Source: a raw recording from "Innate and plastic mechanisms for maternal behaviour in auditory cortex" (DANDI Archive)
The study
The authors image calcium in excitatory or inhibitory neurons of the auditory cortex of female mice while playing pure tones, recorded pup distress calls, or calls morphed in tempo. Virgin females are imaged before and during co-housing with a mother and litter, to ask how much of the cortex's sensitivity to pup calls is innate and how experience and oxytocin shape it.

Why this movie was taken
It is one of many unedited recordings, not chosen for what it shows. It belongs to the baseline set: a pup-naive virgin female (C57BL/6), before co-housing, hearing pure tones in half-octave steps. Sound times are not stored, so no frame can be matched to a tone. One grey panel shows in vivo two-photon imaging of a calcium indicator (type not recorded) in inhibitory neurons; a cell brightens as calcium rises with firing. The clip covers 59.14 s, 232 frames about 0.26 s apart, from raw frames 451-684 of 1450. Each frame is a running mean of 3 (0.8 s), lightly smoothed, with fixed contrast, so brief events are blurred. Motion and bleaching are not corrected; shifts or focus changes can mimic brightness changes. Scale is not recorded; the picture may be rotated or mirrored.

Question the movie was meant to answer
Which inhibitory neurons, if any, change in brightness while tones are played, when, and separately or together?

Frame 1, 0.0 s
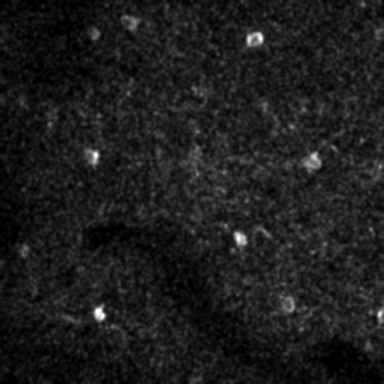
The sparse labelled cells are inhibitory neurons of the auditory cortex, a minority class that, in other work, releases GABA onto nearby excitatory cells and onto each other, setting how strongly and how selectively the circuit responds to sound. About a dozen cell bodies lie scattered across this plane, with short stretches of neurite, such as the thin curved process beside the compact bright cell near the centre. Unlabelled excitatory neurons presumably occupy much of the space between them, and the dark curving band is probably the shadow of a blood vessel.

When tone-driven input from thalamus and cortex makes such a neuron fire, voltage-gated channels admit calcium and the indicator brightens, then fades over hundreds of milliseconds or more as calcium is cleared. The experiment probes which cells pure tones recruit in a pup-naive female, and whether they respond together.

For now, this frame gives only a baseline. Several cells are rings around a dark nucleus, as expected for indicator kept in the cytoplasm of healthy cells. Others look bright and filled, which could mean raised calcium, heavier expression or a section missing the nucleus. One frame cannot separate these, so no cell can yet be called active.

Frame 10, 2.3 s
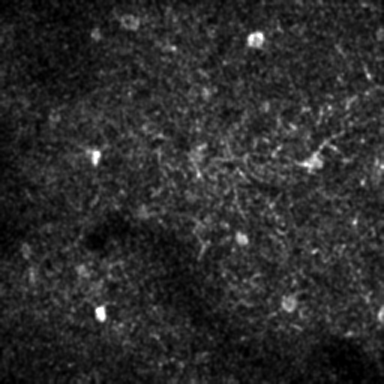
Inhibitory neurites across much of the plane have probably taken up calcium together. The mesh of fine processes is barely visible until 1.5 s, emerges by 2.0 s and is clear at 2.3 s, densest between the centre and the branched cell on the right. That cell's dendrite was already faintly visible, and it brightens along its length together with the cell body, which fits spikes invading the dendrites and opening calcium channels, perhaps alongside synaptic input. Many other threads have no visible parent and may belong to cells outside this plane.

Recruitment of cell bodies is uneven: the left bright cell and the lower-right ring cell brighten modestly, while the upper ring cell had risen earlier, by 0.5 s, and does not join again. The compact central cell is dimmer than at the start and its curved neighbour has faded, so a small focus shift probably contributes. A tone or a change in arousal could drive such a shared rise; the movie cannot say which.

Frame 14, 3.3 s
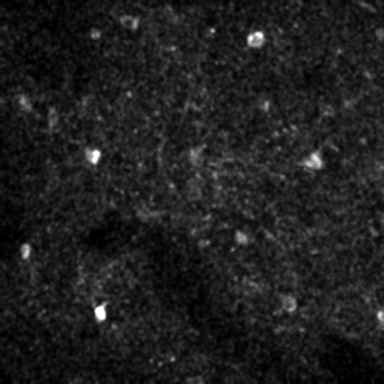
The shared neurite signal is subsiding, probably through calcium clearance as the tissue plane being sampled also changes. The mesh holds until 2.6 s, thins by 2.8 s and is nearly gone at 3.3 s. The branched cell keeps a bright soma while its dendrite fades, as expected if thin processes, with more membrane per volume, extrude calcium faster than the cell body.

Clearance alone does not explain everything. The branched soma changes outline, the lower-left bright cell gains a short process, and different oblique neurites become visible below the centre at 2.8-3.1 s as earlier threads vanish. Tissue movement in depth therefore accompanies the event, but the diffuse neuropil on both sides of the vessel falls smoothly over about half a second, which fits clearing calcium.

Two cells near the left edge, one above the other, brighten progressively, the lower from about 2.6 s and the upper from about 2.8 s. They could be firing late, but may simply be entering focus, so neither is a secure responder.

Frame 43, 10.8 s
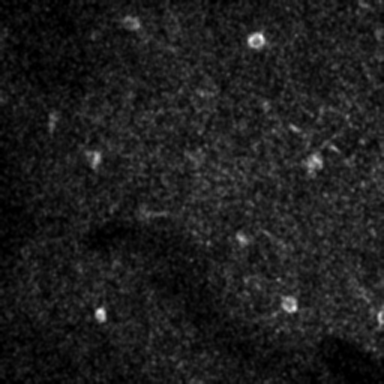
The compact inhibitory neuron just below and right of centre probably fires a burst of its own. Its soma is dim at 3.3 s, doubles to become one of the brightest cells by 4.1-4.6 s, falls, shows a small second bump near 5.9 s and is close to its starting level by 7.2 s. A fast rise with a decay over seconds fits spike-driven calcium entry followed by slower clearance. The upper ring cell also brightens, more slowly, and stays high until about 6 s, so the two overlap here. Other somata hold steady or dim, so a uniform change cannot explain it, though a local depth shift could contribute. Nothing shows that a tone drove it.

The two left-edge cells lose their signal by 4.6 s, as the left bright cell dims and a small upper-left cell fades. This shared loss fits tissue leaving the focal plane, or calcium falling together, and leaves the left-edge pair unproven as responders.

By 10.8 s the lower-right ring cell is brighter and neurites near the branched cell reappear. Its sharper nuclear outline makes refocusing as likely as renewed firing.

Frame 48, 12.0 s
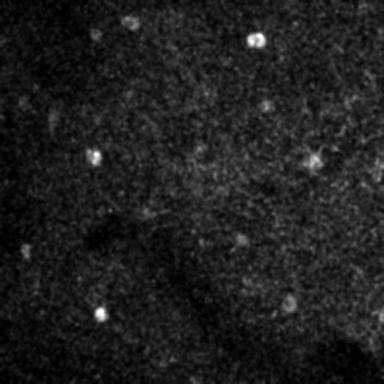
The cortex is probably shifting in depth again, carrying different slices of the inhibitory neurons through the imaging plane, more than the cells are firing together. The lower-right ring cell holds its brightness until about 11.3 s, then dims steadily, and its right-edge neighbour fades. Meanwhile the left and lower-left bright cells brighten, the lower left-edge cell emerges and the small upper-left cell returns.

Calcium alone should not reshape a soma, yet the left cell goes from wedge-shaped to two-lobed and the upper ring cell's outline changes too. The branched cell shows an upward dendrite at 11.3-11.5 s that then weakens, and the lower-left cell briefly shows its short process. That process and the lower left-edge cell also appeared around 3 s, so the tissue is probably revisiting a similar depth, perhaps as the animal moves.

This makes focus the likelier explanation for the lower left-edge cell's earlier rise. Arousal-linked firing may accompany such movement, and the lower-left cell's brightening could include real calcium entry, but neither is separable here.

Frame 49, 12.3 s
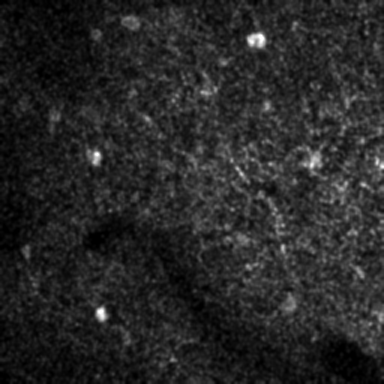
Inhibitory neurites across the centre and right of the plane emerge within a single frame step, probably because calcium rises in many of them as the tissue also moves in depth. Since each frame averages three, the underlying change must be abrupt. A beaded process now runs obliquely from the centre toward the lower-right ring cell, though the frame does not show that it belongs to that cell. Varicosities like these occur on both dendrites and axons of cortical interneurons in other work.

Most somata do not brighten with the mesh. The branched cell holds its level while its fine branches become clearer, and only the right-edge cell gains strong bright spots. The lower-right ring loses its dark nucleus, the left cell loses a lobe and the lower left-edge cell dims, all pointing to a new depth. Widespread brightening of fine neuropil still fits shared input, perhaps from arousal or sound, as at 2.3 s, but does not prove it.

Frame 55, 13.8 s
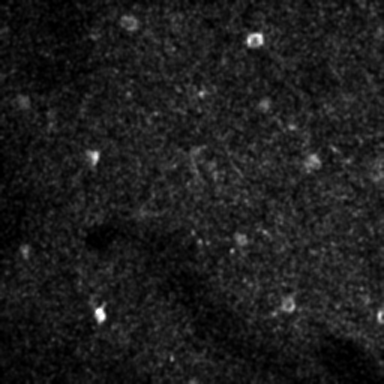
The shared calcium rise in the inhibitory neuropil probably clears while the cortex settles back from a brief depth excursion. The beaded process and mesh are strongest at 12.5-12.8 s, fall sharply by 13.1 s and are mostly gone by 13.3 s. With the frame averaging allowed for, the signal climbs over about half a second and then loses half its excess in roughly 0.3 s, fast but within the half-decay of about 0.14-0.5 s measured for GCaMP6 indicators in vivo [PMC4177405]. The diffuse glow between cells falls at the same rate as the resolved threads and is back at baseline by about 13.6 s, so one process, calcium or depth, could govern both.

The somata show that movement is part of it. The lower-right ring regains its dark nucleus, the left cell returns to a wedge, the branched cell becomes compact as its branches vanish, and the soma just below and right of centre reappears. The upper ring cell dims until about 13.1 s, then recovers, so it was probably leaving and re-entering focus rather than firing.

A tone, or the arousal that comes with movement, could start both the motion and the calcium rise.

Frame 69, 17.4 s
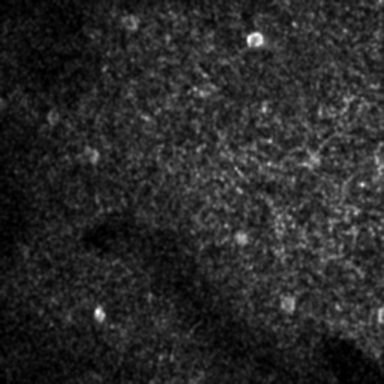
The inhibitory neuropil right of the vessel lights up again, probably through a shared calcium rise combined with another depth shift. Little happens until 16.9 s, when the field is at its dimmest, then the mesh fills this side by 17.4 s. The depth shift is clear in the branched cell: its blocky soma fades from about 16.1 s and reappears as a small star with radiating dendrites. The lower-right ring also loses its clear nucleus, the left cell becomes two-lobed and both left-edge cells vanish, much as at 12.3 s. Somata dim before the mesh appears, so movement probably began first. The broad rise between resolved threads still fits calcium entry, perhaps with arousal.

The branched soma brightens modestly at 15.1-15.6 s without its dendrites, so weak firing is possible but unproven. The compact soma below and right of centre peaks at 16.9 s as several others dim, as it did at 4.6 s; this repeat weakens my earlier burst reading, since a depth shift could explain both.

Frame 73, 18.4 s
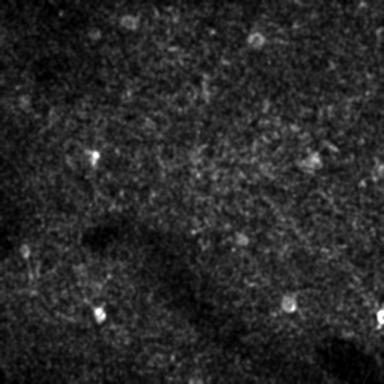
The inhibitory neuropil reaches its strongest signal so far, more than twice its resting level, and then fades, probably as a shared calcium rise decays while the cortex moves back through the imaging plane. The mesh is strongest at 17.7-17.9 s, when the dimmer tissue beyond the vessel has risen by at least as large a factor, and about a third of the rise remains at 18.4 s. Such a broad, proportional increase fits calcium in many processes better than a few threads entering focus.

Movement is still clear. The branched cell passes from a small star with a long curved dendrite to a broad soma beside a detached dendrite segment; calcium clearance could dim that dendrite, but would not widen the soma. The lower-right ring fades until 17.9 s, then recovers its outline, while the upper ring cell loses half its signal. The lower left-edge cell appears with two thin processes, and the lower-left bright cell again shows its short one. Left-edge cells also followed the mesh around 3 s, so these look like repeated visits to similar depths.

The left cell and lower right-edge cell brighten strongly by 18.4 s as the neuropil dims. Either could be firing, but both changed as focus returned, so neither is a secure responder.

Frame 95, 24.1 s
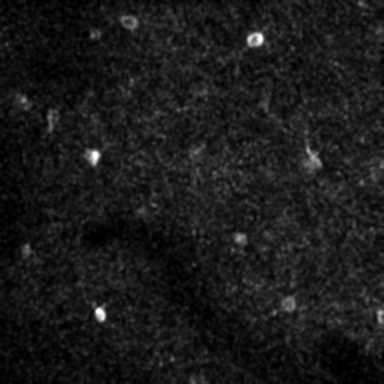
The upper ring cell probably takes up calcium over several seconds, but it does not rise alone. It is dim at 18.4 s, nearly doubles by 19.5 s, holds until 20.5 s and peaks from 21.2 to 22.5 s, then falls by about 40% at 23.6 s and only partly recovers by 24.1 s. The branched cell brightens with it, peaking at 21.5 s at almost twice its level of 19 s without extending its dendrites, and the left cell climbs to its own peak near 23.0 s. Shared drive could recruit these cells in overlapping turns, but a slow depth drift that centres one soma after another would look similar. The lower-left bright cell stays almost level and the neuropil stays low, so overall brightening cannot explain it.

The shared neuropil signal has largely decayed by 19.5 s, without another strong mesh, which fits calcium falling across many processes.

Slower depth drift probably continues. By 23-24 s the branched cell shows the upward dendrite last seen around 11.3 s, while the lower-right ring and right-edge cell fade and an elongated structure emerges above the left bright cell. The compact soma below and right of centre brightens a little by 23.0 s, which leaves firing unproven.

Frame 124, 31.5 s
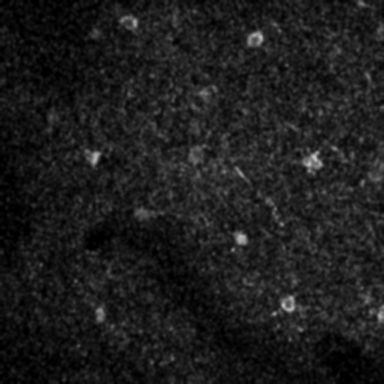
The compact inhibitory neuron just below and right of centre probably holds raised calcium for several seconds, although slow depth drift still confuses the reading. Its soma doubles by about 26.1 s, stays there until 27.6 s, then peaks near 28.3 and 29.7 s. Two peaks on a raised baseline fit repeated bursts with incomplete clearance. During the first part the branched and left cells are dim, as in its earlier rises, and it loses about a third of its brightness by 30.2 s as both recover, so a change of section cannot be excluded.

The upper ring cell does not stay high. It peaks near 25.1 s, falls by more than a third by 26.1 s, partly rebounds at 27.6 s, sinks to half by 29.7 s as the compact cell peaks, and briefly returns at 30.2 s. Both cells dim by 31.5 s just as oblique and beaded neurites appear and the branched soma becomes star-shaped, so a new depth probably contributes to their fall.

The lower-left cell fades by 27.6 s, losing its short process, and stays low. Calcium clearance is possible, but the left-edge cells vanish or weaken too, favouring drift.

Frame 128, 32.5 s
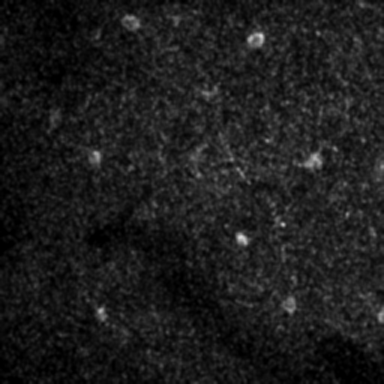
The cortex is probably still moving in depth, so the imaging plane cuts the inhibitory neurons at new levels, with no clear shared calcium rise. The lower-right ring cell dims and its dark nucleus fills in from 31.7 s, as expected if the plane slides toward the cap of the soma, where cytoplasm covers the nucleus. The branched cell turns from a star into a broader soma with a leftward process, and the left cell loses its wedge shape. The beaded process fades except for one varicosity near its lower end, while other fine threads emerge by 32.5 s without a clear rise in the diffuse neuropil.

The compact soma below and right of centre dims until 32.0 s, then rebounds above its 31.5 s level. New spikes could cause this, but its outline also becomes oblique, so refocusing is at least as likely. The upper ring cell stays at about half its brightness of 25 s with its nucleus clear, so it has probably stopped firing strongly.

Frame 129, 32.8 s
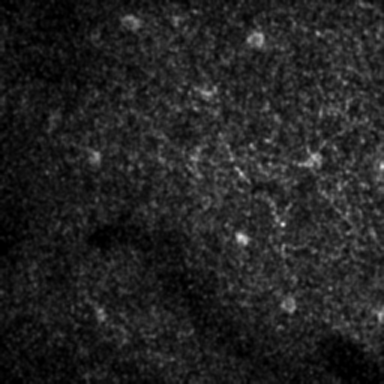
Inhibitory neurites right of the vessel light up again within a single frame step, probably from a shared calcium rise together with another depth shift. The branched cell extends two dendrites upward from a narrower soma, and a thread appears running away below it that may be its own. The beaded process, already traced faintly at 31.5 s, returns above its bright varicosity.

The diffuse neuropil brightens too, even faintly beyond the vessel, which fits calcium entering many unresolved processes. Yet most somata do not join in: the upper ring, left and lower-left cells dim, and the compact soma is unchanged. The lower-right ring looks rounder with a darker centre, and the right-edge cell regains a bright spot, as at 12.3 s, so the plane is probably revisiting a similar depth.

The neuropil rises that began at about 1.9, 12.2, 17.4 and 32.7 s are separated by 10.3, 5.2 and 15.3 s, each within about 0.1 s of a multiple of 5.1 s. Spacing this exact suggests an outside clock, most simply the tone schedule or movements it triggers, although no rise can yet be matched to a tone.

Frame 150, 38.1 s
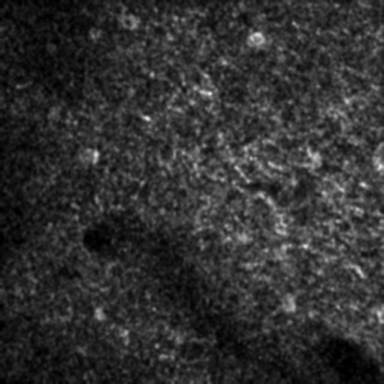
The inhibitory neuropil flares again at 38.1 s, nearly as strongly as at 17.9 s, probably because calcium rises across many processes as the cortex shifts in depth. The 32.8 s mesh is mostly gone by 33.8 s and the neuropil stays quiet through 37.4 s. Then neurites fill the area right of the vessel, and the dimmer tissue beyond it roughly doubles too. The compact soma nearly disappears, the right-edge cell shows a large ring and the vessel's dark end looks rounder, all favouring a new plane. Yet the diffuse brightening is too broad to be a few threads entering focus.

Before this, individual somata vary separately. The upper ring cell climbs from 34.6 s to a peak near 36.9 s and falls again as the flare begins. The compact soma instead brightens by 34.3-34.8 s together with the lower-right ring, drops by half at 36.4 s and recovers by 37.4 s, so it and the upper ring are not simply co-active. Firing is plausible in both, though slow drift could favour one section and then the other.

This fifth onset comes 5.2 s after the last, again on the 5.1 s spacing, which strengthens the case for a timed trigger such as the tones.

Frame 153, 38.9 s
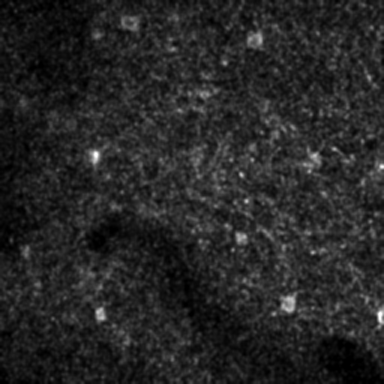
The inhibitory neuropil is probably clearing its shared calcium while the cortex springs back from a brief depth excursion. The mesh is at its height at 38.4 s, loses its sharpest threads by 38.7 s, and about 40% of the rise remains at 38.9 s. With the frame averaging allowed for, the excess halves in roughly 0.4 s. This is a gradual decay rather than an on-off step, and within the range reported for GCaMP6 indicators in vivo [PMC4177405]. Threads and diffuse glow fall together.

The compact soma and lower-right ring regain their outlines as the large right-edge ring shrinks to a spot. The vessel's round dark end also becomes less regular, a change neuronal calcium cannot produce, so returning tissue accounts for part of the fading.

The left cell brightens sharply while narrowing, and the lower left-edge cell reappears, as after earlier meshes, so neither is a secure responder. The upper ring cell has lost more than half its peak brightness as its nucleus blurs. A new section could explain this, but clearance after its earlier rise could add to it.

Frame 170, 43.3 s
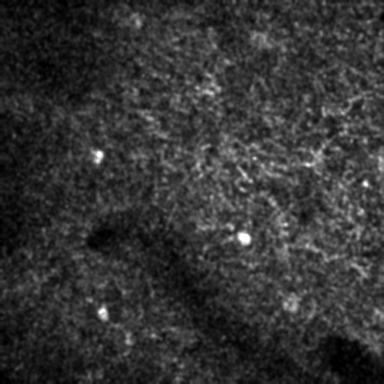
The compact inhibitory neuron just below and right of centre gives its best evidence yet of firing. Its soma is dim through 40.5 s, nearly doubles by 41.2 s, sags slightly at 41.5-41.7 s, then climbs higher to a peak at 42.5 s and stays bright. Two spike bursts, the second adding to uncleared calcium, would fit. The branched cell changes little and the upper ring cell dims, so uniform brightening cannot explain it. It is not alone, however: the lower-right ring almost doubles from 40.2 to 41.2 s and holds until 42.5 s, and the lower right-edge cell peaks at 41.7-42.0 s. These cells may share a drive, or a section that suits all three. The lower-left cell brightens earlier, by 39.7 s.

By 43.0-43.3 s the inhibitory neurites flare on both sides of the vessel, with resolved threads mainly to its right. The branched cell narrows and shows long dendrites while the ring cells blur, again indicating a depth shift alongside a probable neuropil calcium rise. The compact soma nearly vanished in the 38.1 s flare but now persists, consistent with high calcium or a different depth. This onset comes 5.0 s after the last, strengthening the suggestion of a timed trigger, though several such slots had no flare.

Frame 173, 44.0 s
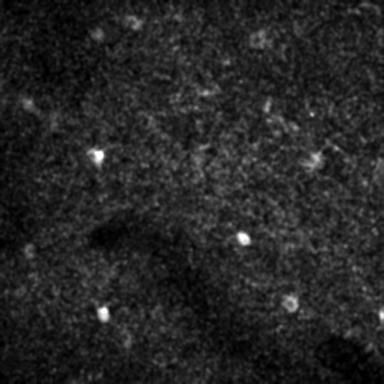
The cortex is probably moving back from its brief depth excursion, while the compact inhibitory neuron just below and right of centre keeps its calcium high. Its soma stays among the brightest through 44.0 s, even as the surrounding tissue changes section. That persistence strengthens the firing interpretation of its rise from 41.0 s, although near-white brightness may hide small changes, and new spikes cannot be told from slow clearance.

The neurite mesh holds at 43.5 s, thins by 43.8 s and is mostly gone at 44.0 s. The branched cell's soma broadens as its long dendrites vanish, the lower-right ring regains its dark nucleus, and different short neurites emerge above the branched cell. Falling calcium cannot produce these changes of shape, though it could add to the diffuse dimming on both sides of the vessel.

The left and lower-left cells strengthen, and the left-edge and lower right-edge cells reappear, as after earlier flares. This repeated sequence favours refocusing over delayed firing in them.

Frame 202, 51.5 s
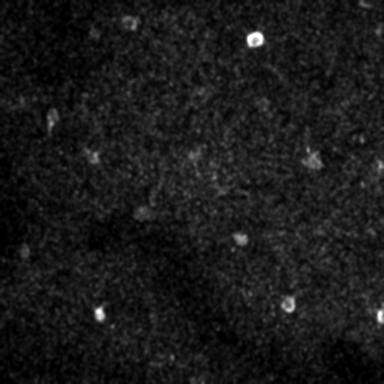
The upper ring cell now gives its strongest evidence of firing. Its soma is only modestly brighter through 46.6 s, more than doubles by 47.9 s, dips at 48.6 s during a neurite flare, then climbs to a high level by 51.5 s. The branched and lower-left cells do not rise with it, while the neuropil ends lower, so repeated spiking fits better than uniform brightening.

The compact soma dips to about 60% of its level at 44.8 s, recovers by 45.6 s, and drops after 46.6 s as the ring cell climbs. Its calcium has probably cleared after the earlier firing, but its blurred edges at 47.6 s suggest a depth change too. The opposite changes argue against shared recruitment; they do not show that one cell inhibits the other.

The neurite flare begins at 48.1 s, peaks at 48.4-48.6 s and is mostly gone by 49.7 s, with the branched cell again star-shaped. Its onset is 5.2 s after the last, on the same regular spacing. A faint cell near the centre more than doubles with bright spots along its process, as it did at 2.6 s, so the flares do not all light the same neurites. Meanwhile the left cell fades, a dim soma emerges beside the vessel and the upper left-edge soma becomes elongated, so slow depth drift probably continues.

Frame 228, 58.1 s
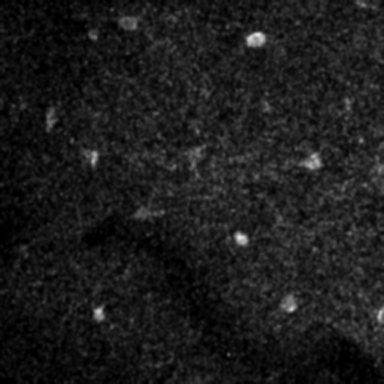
The upper ring cell's calcium probably clears after its strong rise: its soma drops by about 40% at 52.5-52.7 s. It rebounds to about 80% of its peak at 54.3 s, falls to its low at 55.3 s, and partly recovers by 58.1 s. Its nucleus is then filling in, so a new section could explain the last change.

The compact soma runs opposite at first. It doubles to a peak at 53.0-53.3 s, halves by 54.3 s just as the ring cell rebounds, peaks again at 56.1 s, falls by 56.8 s and rises with the ring cell at 57.6-58.1 s. Opposition is therefore frequent but not fixed. The left cell flares by 55.8-56.1 s and fades afterwards; firing is plausible, but refocusing remains possible.

Depth shifts continue. The branched cell shows long dendrites at 55.0-55.8 s, then becomes compact, and the faint soma beside the vessel comes and goes with thin processes, which calcium alone would not explain. The neuropil rises by only about a quarter, peaking at 55.3 s, far weaker than the earlier flares, and it falls about 2 s after a regular 5.1 s slot near 53.2 s that stays empty. It is probably a different, spontaneous event, such as an unprompted movement, rather than one of the regular flares.

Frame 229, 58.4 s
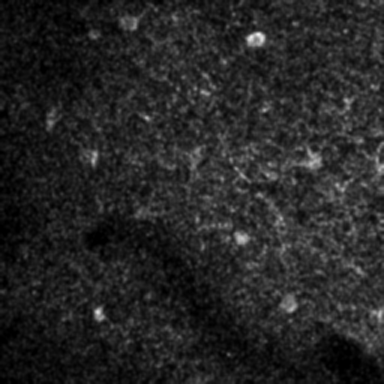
The inhibitory neuropil probably takes up calcium together again as the cortex lurches in depth, bringing a neurite-rich level of the network into the imaging plane. Within one frame step, fine processes emerge right of the vessel, including a beaded row beside the compact soma and oblique stretches below the branched cell. That cell narrows and gains an upward dendrite, while a large ring appears at the right edge and the vessel's dark end looks rounder, both as at 38.1 s. These shared landmarks suggest a return to a similar depth.

Most somata do not join in: the compact cell dims and blurs, the left cell weakens, and the upper ring cell stays bright with a clearer nucleus. The diffuse neuropil also rises, more faintly beyond the vessel, as expected if many unresolved processes are active.

This onset comes 10.2 s after the flare of 48.1 s, so all eight strong flares now fall within 0.1 s of one 5.12 s rhythm, with four slots left empty. Chance spacing is very unlikely. A tone schedule could trigger movement, synaptic drive or both; in other work, tones alone can evoke brief whisking and whole-body twitches in mice [PMC13326863]. Without sound times the tone itself remains a guess.

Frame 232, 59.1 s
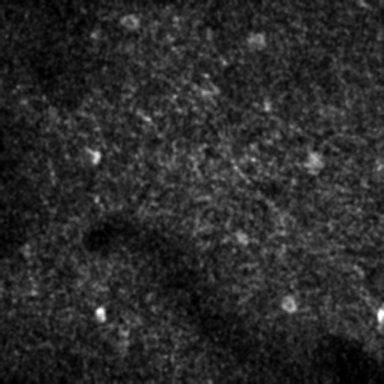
The shared flare in the inhibitory neuropil begins to fade as the cortex springs back from its depth excursion. The curved and beaded processes strengthen through 58.6-58.9 s, then weaken in one step, while about two-thirds of the diffuse rise still remains at 59.1 s. That pace matches the earlier flares and is compatible with calcium clearance. The branched cell simultaneously trades its upward dendrite for a compact soma, the lower-right ring regains its dark nucleus and the large right-edge ring disappears, so movement contributes as well.

The upper ring cell roughly halves between 58.4 and 58.9 s, while the mesh is still strong. It also dimmed during or after the flares of 12.3, 17.4 and 38.1 s, so its brightness at 58.4 s was probably at least partly a sectioning effect, and its earlier jumps deserve similar caution. The left and lower right-edge cells brighten with the return, as after earlier flares, so neither is a secure responder.

Overall, the upper ring and compact cells remain the best candidates for firing on their own, mostly separately, with no demonstrated link to tones. The neuropil is the opposite case: its regular timing makes it the likeliest tone-linked response, though calcium and movement are not fully separated.

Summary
Inhibitory neurons turn synaptic drive into spikes that admit calcium, and in other work their GABA release shapes the cortex's response to sound. Here about a dozen somata lie among fine neurites, and two processes overlap.

First, the neuropil flares eight times, beginning near 1.9, 12.2, 17.4, 32.7, 37.8, 42.9, 48.1 and 58.3 s. Signal rises to 1.6-2.3 times its resting level right of the vessel and by a similar factor beyond it, then loses half its excess in about 0.3 s. Somata and the vessel change outline at the same time, so the tissue moves in depth. Movement alone explains the flares poorly: threads already visible between flares become 1.6-1.9 times brighter, and the fading is within the half-decay of GCaMP6 indicators in vivo [PMC4177405]. A shared calcium rise together with movement is the best reading.

Second, two somata vary largely on their own over seconds. The upper ring cell is high near 0.5, 5.5, 15.5, 22, 25, 36.9 and 50-52 s. The compact cell below and right of centre peaks near 4.4, 28-30, 42.5, 53.2 and 56 s. Spiking with slow calcium clearance fits both, but sectioning contributes.

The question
The movie answers this partly. The compact cell is the best single candidate: it climbs in two steps at 41.0 and 42.5 s while the upper ring cell dims, and at the 43 s flare it is about twice as bright as in most of the others, although the section looks similar. The lower-right ring rises with its first step, so it is not wholly alone. The upper ring cell is second, clearest at 47-52 s; at 21.5 s the branched cell rises with it. The two usually alternate, with overlaps near 5 and 58 s. The right-edge cell brightens with all eight flares and in none of the empty slots, but it may simply enter the plane. The left, left-edge and lower right-edge cells follow refocusing and are not secure responders. The neuropil brightens together on a fixed clock, so tones probably drive or trigger it. Which tone, and whether by synaptic drive or by movement, is not answered.

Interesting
1. All eight flares fall within 0.1 s of a 5.12 s rhythm, 20 imaging frames; four slots, near 7.1, 22.5, 27.6 and 53.2 s, are empty, and a weak rise at 55 s is off schedule. Two other tone recordings, one from this mouse and one from another, flare at the same spacing and at nearly the same phase counted from the start of recording. The tone schedule is the likeliest clock. Confidence is high for a timed trigger, moderate for the tones. Aligning the sound log, with silent trials and each tone's frequency, would test it and show whether the empty slots hold less effective tones.

2. The flares combine motion and probable calcium. Tones alone can evoke brief whisking and whole-body twitches in mice [PMC13326863], so sound could reach this neuropil by synaptic drive, by movement and arousal, or both. Threads and diffuse glow rise and fall together, so their timing does not separate these. Confidence is moderate that calcium rises. A calcium-independent structural marker, with face video and depth tracking, would separate them.

3. The compact and upper ring cells often change in opposite directions, notably near 29.7, 42, 47.6 and 54.3 s. They may receive different inputs or belong to different interneuron subtypes, or one drift may favour each in turn. Confidence is moderate for separate activity, low for any interaction. Volumetric imaging, then subtype staining, would test this; paired recordings would test for a connection.

